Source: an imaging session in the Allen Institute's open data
# Motor cortex follows a water spout that it only partly controls

One neuron in this mouse's motor cortex was wired to a water spout. When the neuron brightened, the spout stepped towards the mouth. The mouse earned 210 rewards in 238 trials, which looks like mastery. Yet the neuron became no more active as the session went on. Its red calcium indicator faded, the mouse began to fail, and the threshold for moving the spout was lowered so far that noise in the measurement could usually bring the water by itself.

That side effect is informative. The spout now often moved at moments that the cortex had not chosen, so the circuit's response to the spout can be told apart from its command to it. Several neighbouring cells answered each small step in about a tenth of a second. They belonged to a larger group that was active while water was on its way and fell quiet once the mouse had it. A second group then took over. The neuron in charge of the spout was a member of the first group, and it too responded, weakly, to the steps it caused.

## The circuit and the task

Layer 2/3 of motor cortex receives input from sensory cortex and thalamus, is recurrently connected, and drives the deeper neurons that send commands out of the cortex. Here 19 hand-picked cells in primary motor cortex, 125 µm deep and so near the top of that layer, were imaged about 19 times a second for 38 minutes. The mouse was a head-fixed, four-month-old male carrying the red indicator jRGECO1a under the Thy1 promoter, so the cells are probably pyramidal neurons. It had also been prepared for targeting noradrenaline neurons, but nothing reported here measures that system.

A trial began with the spout pulling back and a tone. Whenever the chosen cell, the conditioned neuron, was brighter than a threshold, the spout advanced in steps of 0.7 mm, faster for a brighter signal. Nine steps within 10 s brought it to the reward position, where a lick released water. After 2 s for drinking, the next trial waited until the signal had stayed below threshold for half a second. There were two blocks, of 85 and 153 trials, separated by a pause of about two and a half minutes. The mouse licked ahead of the water in its earliest trials and probably knew the task already.

In a published version of this task, using a green indicator, mice roughly doubled the conditioned neuron's activity within 40 trials while most other cells changed little (Daie and colleagues, 2026 preprint). All measurements below come from this one session. Activity is given as a percentage of each cell's resting brightness, and changes are in points on that scale.

## The neuron faded, and noise took over much of its job

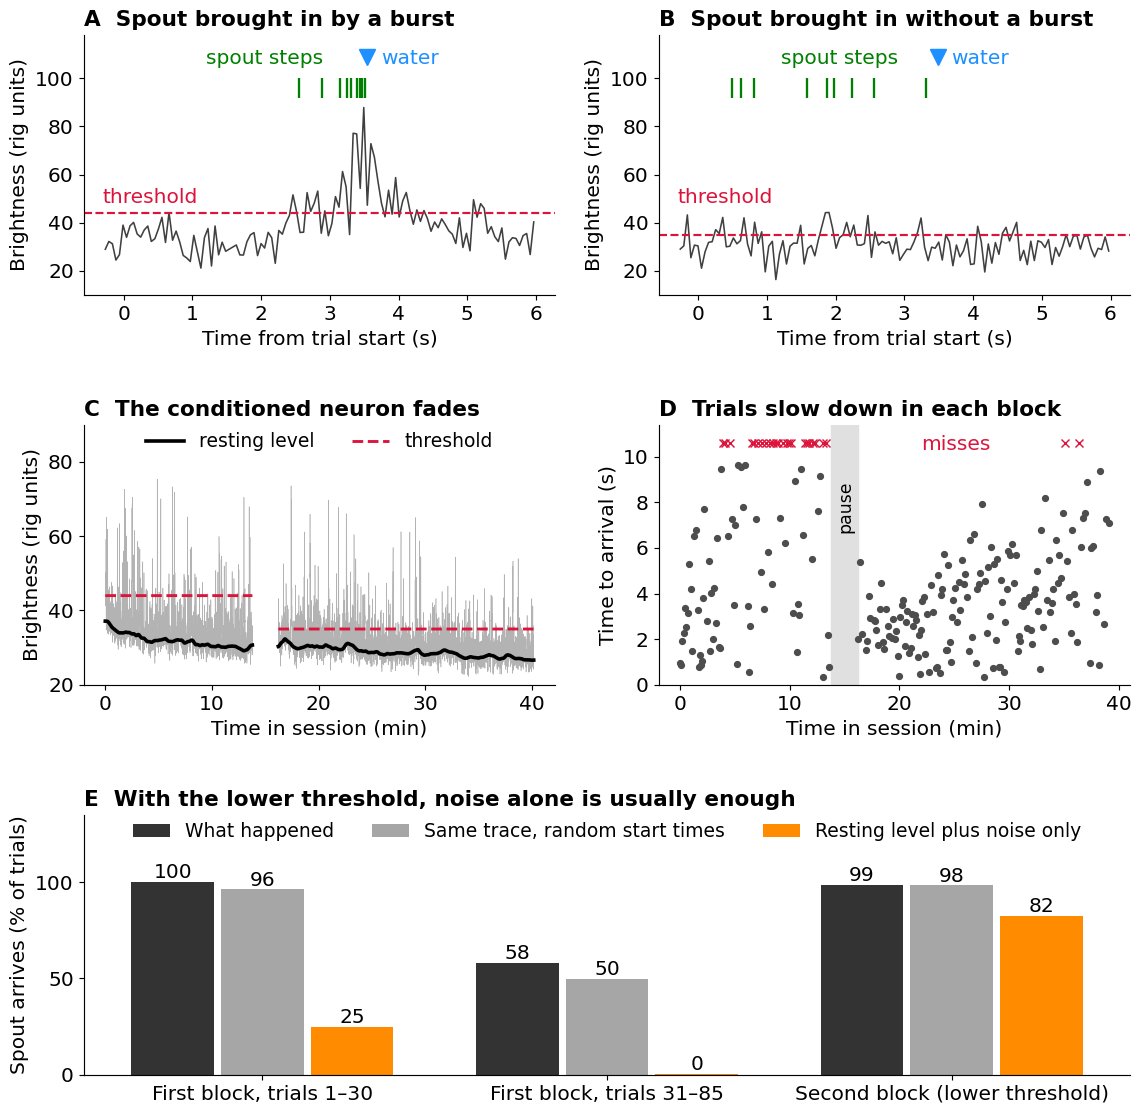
The conditioned neuron brought the spout in on all of the first 30 trials, in a median of 2.7 s. On the next 55 trials it succeeded only 58% of the time, and rewards fell from 7.6 to 3.3 a minute. The threshold was then lowered by a fifth, and the spout arrived on 99% of the remaining trials.

The slump was largely optical. Every cell dimmed during the first block, the median cell by 27% and the conditioned neuron by 15%, while the threshold stayed fixed. The neuron's recorded signal, replayed through the spout's rule, reproduces the outcome of 230 of the 238 trials. With its early resting brightness restored, the same activity succeeds on 91–96% of the trials in the slump.

The recovery came from the new threshold, which sat inside the noise. The neuron's measured brightness jittered by about 18% from frame to frame, and one bright frame could trigger a step. A simulated cell with that jitter and no bursts at all brings the spout in on 82% of second-block trials, against 9% in the first block. A less conservative estimate of resting brightness raises these figures to 95% and 27%. In the real session, a burst accompanied 76% of arrivals in the first block and only 42% in the second. The neuron still mattered for speed: second-block arrivals took a median of 2.1 s with a burst and 3.9 s without one.

The fading is probably bleaching, and part of it may be reversible. After the pause, 17 of the 19 cells were brighter again, and the median cell had gained 11%, although the conditioned neuron gained nothing. This indicator is known to switch between brightness states under blue light (Dana and colleagues, 2016). Whether something similar happened here is a guess, since renewed arousal could also have brightened the cells.

## Its bursts were irregular and did not increase with practice

The conditioned neuron produced 201 clear calcium transients, about five a minute, each probably a short burst of spikes. The median burst peaked 57% above rest and the largest 142%. The average burst was about a third of a second wide at half its height. The intervals between bursts were about as variable as those of a random process, with a standard deviation equal to their mean.

This made it one of the busiest cells in the sample. The median cell had 1.5 detectable events a minute, and four cells supplied 55% of all events. Small events are lost in the noise, so these are lower bounds.

Practice did not raise the neuron's output. During trials it burst 11.5 times a minute at first, 7.6 times during the slump and 5.8 times in the second block. Its response in the first second of a trial was about 9%, 11% and 9% over the same three periods. There is one hint of learning. Within the first block that response trended upward more than any other cell's, but the trend was weak (rank correlation 0.21, p = 0.055) and did not continue.

The neuron's timing was only modestly useful. It burst about 1.4 times as often during trials as in the wait between them. Trials started at random moments in its signal succeed almost as often as the real ones, though they take 0.6–0.8 s longer on average. With the lower threshold, the wait before the next trial was prolonged after 70% of rewards, up from 26%, and once lasted 15 s. This was mostly noise: at most a fifth of those waits contained a burst.

A plausible reason for the lack of learning is that reward carried too little information about this cell. At first its existing activity was enough. Later, water came whether or not it burst. The slump, when bursts mattered most, lasted only ten minutes. Waning thirst may also have contributed. Drinking bouts shrank from about 20 licks to 11, and the mouse ignored three of the last four arrivals. Events in the neighbouring cells that shared the neuron's timing also halved, so the decline was not particular to this cell, and the fading indicator could account for some of it.

## Two groups of cells take turns around the reward

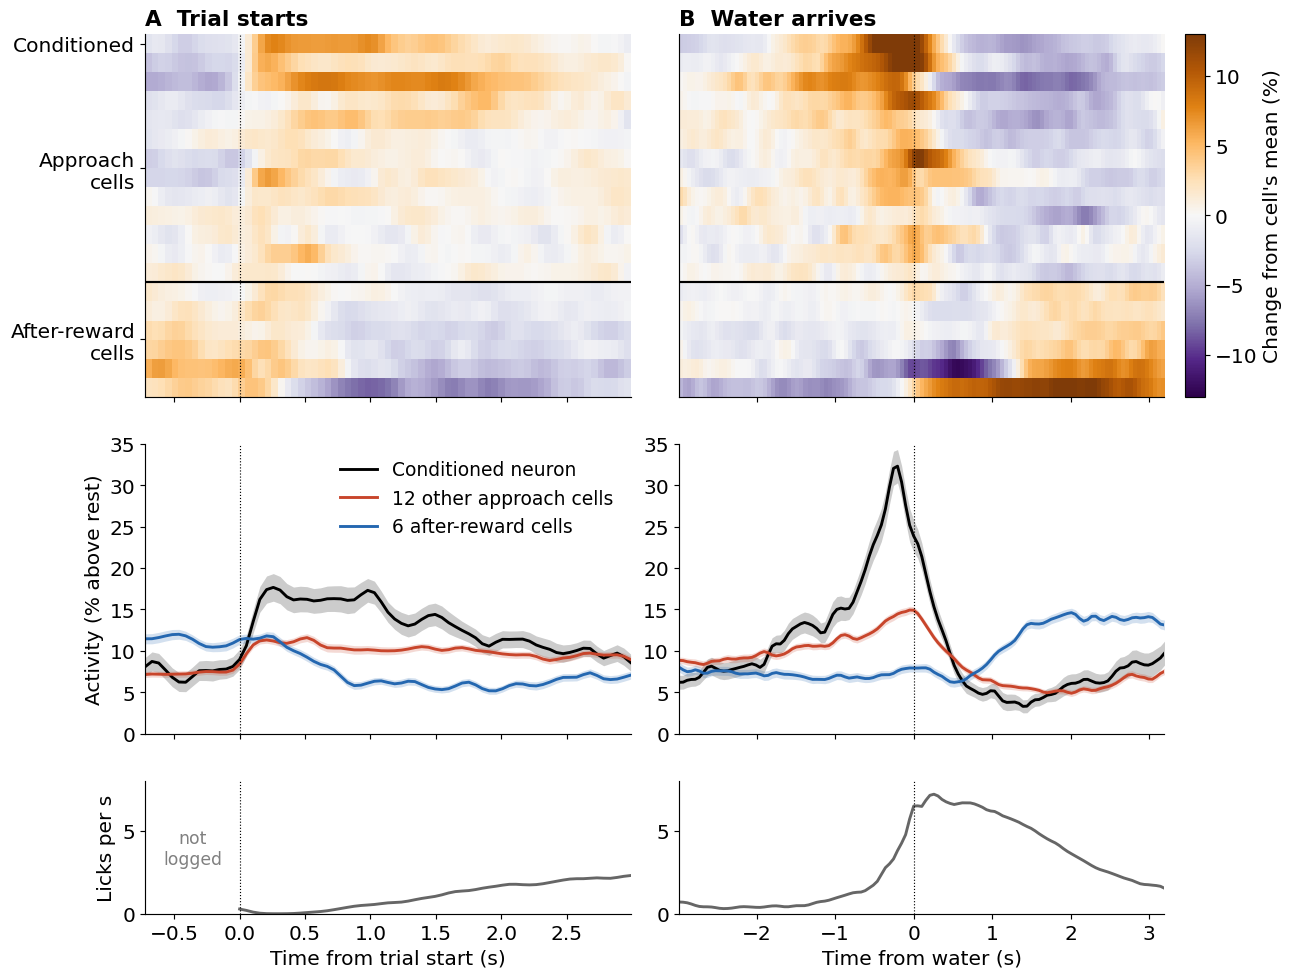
All 19 cells distinguished the last second before water from the period 1.5–3 s after it, by more than randomly shifted reward times would produce. Thirteen, including the conditioned neuron, were more active before. These can be called approach cells. The other six, the after-reward cells, were more active afterwards. In the figure, each row of the colour map is one cell, and shading around the curves shows the standard error.

The approach cells rose as a group when a trial began, climbed further as the spout came close, and peaked at about the moment of reward. Ten of the 13 peaked within 0.4 s of it. Their activity then fell by more than half within a second. Leaving out the conditioned neuron, whose peak before reward is guaranteed by the task, the group went from 13% above rest to 6%.

The after-reward cells did the reverse, going from 7% to 14%. One began to rise with the first licks, but the group as a whole rose about a second after the water, and its members peaked between 1.3 and 3.6 s. They remained active into the wait and shut down during the first second of the next trial.

This division outlasted the change of threshold. The cells' preferences in the two blocks correlated at 0.92. A readout of the 18 other cells, fitted on the first block, told single seconds before and after water apart with 84% accuracy in the second. Still, the groups are two ends of a range. Three weakly tuned cells lost most of their preference in the second block.

Brain movement is an obvious rival, because the tissue shifted by about 2 µm on average during drinking and occasionally jumped as far as 34 µm. However, measured displacement explained less than 5% of any cell's variation, and every cell kept its preference in the stillest frames. Allowing for image quality as well reduced the typical preference by about a fifth. A glow shared by the surrounding tissue could not drive two sets of cells in opposite directions, though it could account for the four weakest approach cells.

The groups could take turns by inhibiting each other, or follow separate inputs active in different phases of the behaviour. Once their average task responses are set aside, cells within a group correlate at 0.12–0.14, and cells in different groups at 0.06. That positive value gives no support to inhibition, but shared glow could hide it.

## Approach cells answer the spout's movements

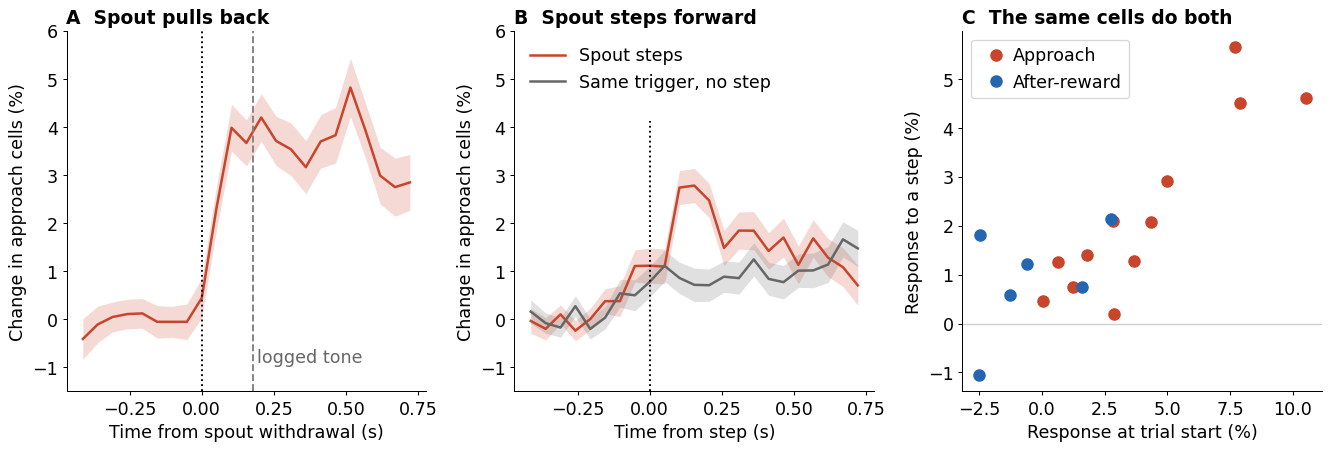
Activity that builds before a reward in motor cortex is easily read as a command. Here at least some of it was a response. At the start of a trial the approach cells rose by 4%, and the conditioned neuron by about 10%. The group's rise was essentially complete about 0.1 s after the spout began to withdraw, ahead of the tone logged at 0.18 s. The margin is only a frame or two, but the moving spout is the likelier trigger.

The steps driven by noise give a cleaner test. There were 458 isolated steps with no burst in the conditioned neuron nearby. About 0.1 s after such a step, the other approach cells jumped, averaging 2.3% above their earlier level. When the neuron's signal flickered in the same way between trials, with the spout disconnected, they rose by only 0.9% and showed no jump (p < 0.001 for the difference). Flickers within trials that just failed to move the spout produced no jump either. The response was just as large when no lick touched the spout, and similar for early and late steps in the approach. The after-reward group showed no reliable extra response.

Four cells carried most of the effect, rising by 3–6% per step. Of the conditioned neuron's 18 neighbours, these were also the four that responded most at the start of a trial, and across all 18 the two responses correlated at 0.84. The same cells thus seem to register that the spout has moved, in either direction.

In the published task, a pole on the spout lets the mouse follow it with its whiskers, and whisker sensory cortex is known to project densely to part of motor cortex (Sreenivasan and colleagues, 2016). Touch arriving by that route is a reasonable guess. The sound of the motor or a quick flinch would fit too, and brain position was sampled too slowly to exclude a brief jolt.

The feedback also reached the conditioned neuron. Within trials, and allowing for how bright it already was, it stood 3.6% higher 0.1–0.35 s after a step than after a flicker that moved nothing (545 steps, standard error 1%). Between trials, crossing the same threshold added a negligible 0.4%. Each step thus seems to excite the neuron that causes the next, making the loop weakly self-reinforcing. Whether this hastened the water is unknown.

## The switch follows reward, not licking alone

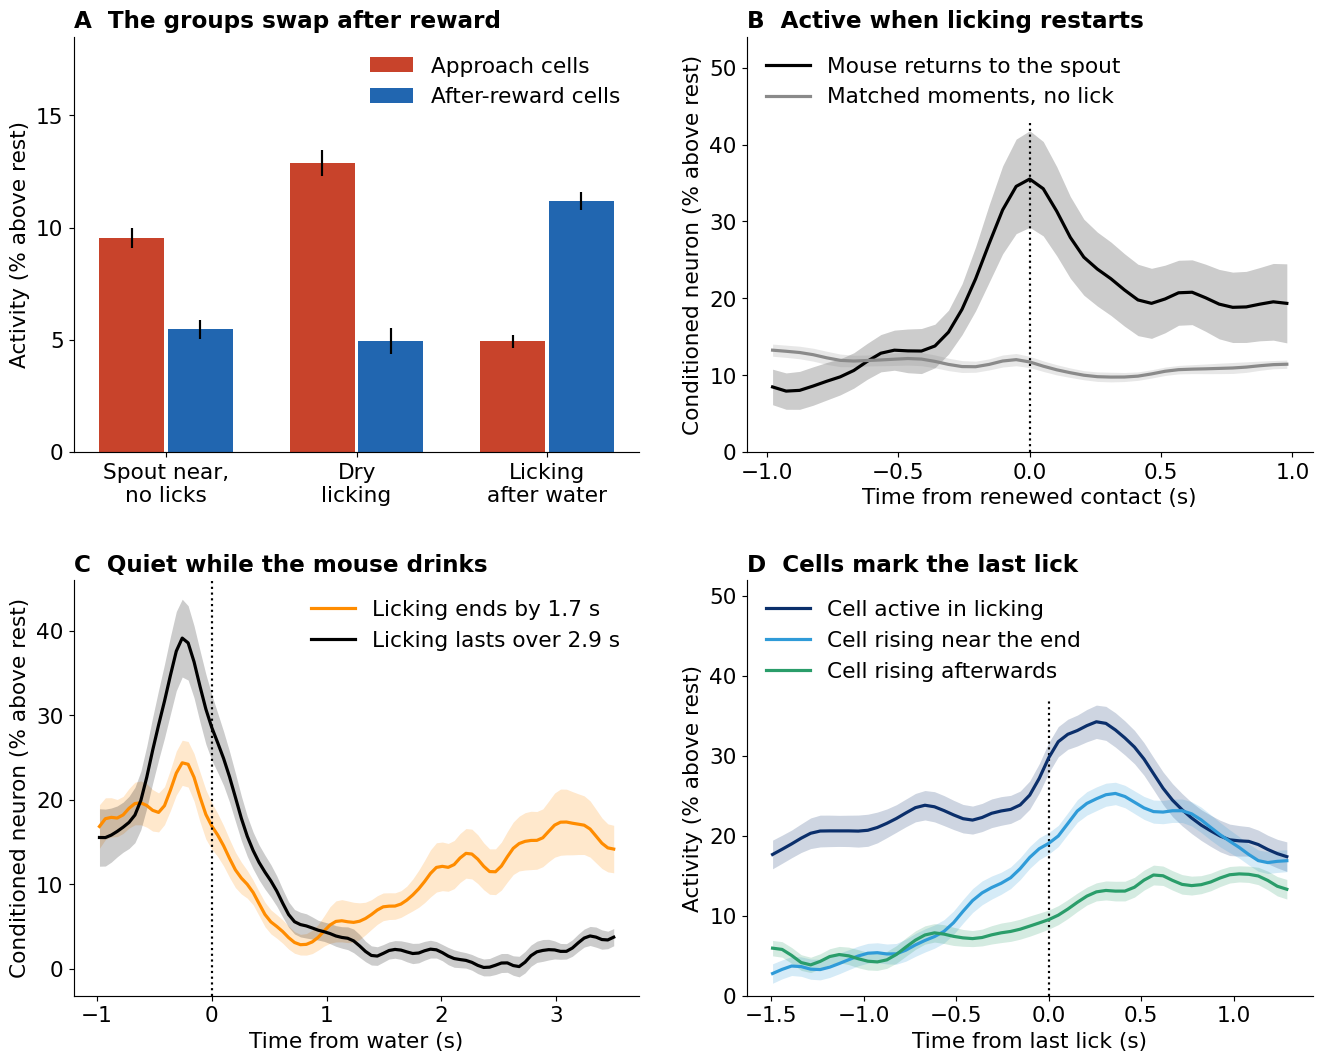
The mouse often licked the spout before it was close enough to pay out. These dry licks separate licking from drinking. With the spout near and no licking, the approach cells stood 10% above rest. During dry licking they rose to 13%. During licking after water they dropped to 5%. The after-reward cells stayed near 5% in the first two conditions and rose to 11% in the third. Dry and rewarded licking ran at a similar pace, about five and six licks a second. The contrast remained over a second after any step, so step responses do not explain it.

Licking as such therefore does not turn the approach cells off. They remain on while the mouse is still trying and turn off when it has succeeded. They may be receiving a signal that the goal has been reached. Alternatively, they may follow the stretching and bracing that go with reaching for a distant spout, which would stop when it arrives. Water typically came just 0.1 s after arrival, and the dry licking amounts to only 50 s over 75 trials, so the session cannot decide between these readings.

Dry licks say little about the conditioned neuron, because a burst would bring the spout in and end them. A fairer test comes after drinking, when the mouse sometimes paused and then touched the disconnected spout again. Across 45 such returns the neuron averaged 28% above rest, against 11% at matched moments without a lick (p < 0.001). It began to rise about 0.3 s before contact, and burst on a quarter of the returns. Starting to reach for the spout may be one of the actions that engage it.

## The end of drinking is an event of its own

The conditioned neuron was nearly silent while the mouse drank. In the first block it burst 0.6 times a minute during drinking, against 8.4 during trials. Its return followed the mouse's behaviour more than the clock. Between 2.3 and 3.2 s after water, it stood 15% above rest if the mouse had finished early, and under 2% if the mouse was still licking. This held within each block, so it is not a by-product of bouts shortening over the session.

Other cells marked the last lick itself. Across about 150 bouts that the mouse ended of its own accord, six cells, three from each group, rose at that moment by more than the time since reward predicts, four of them clearly. The figure shows the three after-reward cells. One was active throughout licking and added a peak about 0.3 s after the last lick. A second began climbing about half a second before the last lick. The third, a borderline case, rose more slowly and stayed up for at least a second afterwards.

So part of what looks like a late response to reward is tied to stopping. Purkinje cells in the cerebellum are known to ramp before a lick bout ends (Gaffield and colleagues, 2022), and the cerebellum reaches motor cortex through the thalamus. These cells might receive such a signal. They might equally follow swallowing or a change of posture. The brain also settles back into place as drinking ends, which makes this result more exposed to motion artefact than the others.

## The conditioned neuron bursts in company

When the conditioned neuron burst, 14 of the 18 other cells brightened by more than chance, and 12 still did after allowing for trial timing and licking. The strongest partners rose by 10–15%, against about 50% in the neuron itself. Its two closest partners, with correlations of 0.42 and 0.37, were both among the four cells that answered the spout's steps. None was a second view of the same cell, since their frame-to-frame noise was essentially independent.

The smallest of these shared rises could be stray light from surrounding axons and dendrites. The large, selective ones suggest common input. A clue to its source is that during bursts the image matched its reference about 9% less well, both within and between trials. That is what would happen if the mouse moved, although brightening cells can also spoil the match. The best guess is that the neuron bursts with some movement of the body or face, as part of an ensemble that is already engaged when the mouse goes after water.

No measure of pupil or body movement was available, so arousal and movement cannot be separated here. The 19 cells were also chosen by hand, and their proportions need not hold for the layer. Within those limits, this patch of cortex tracked the spout, the reward and the end of drinking, and it kept the same division of labour after the reward had largely stopped depending on its bursts.

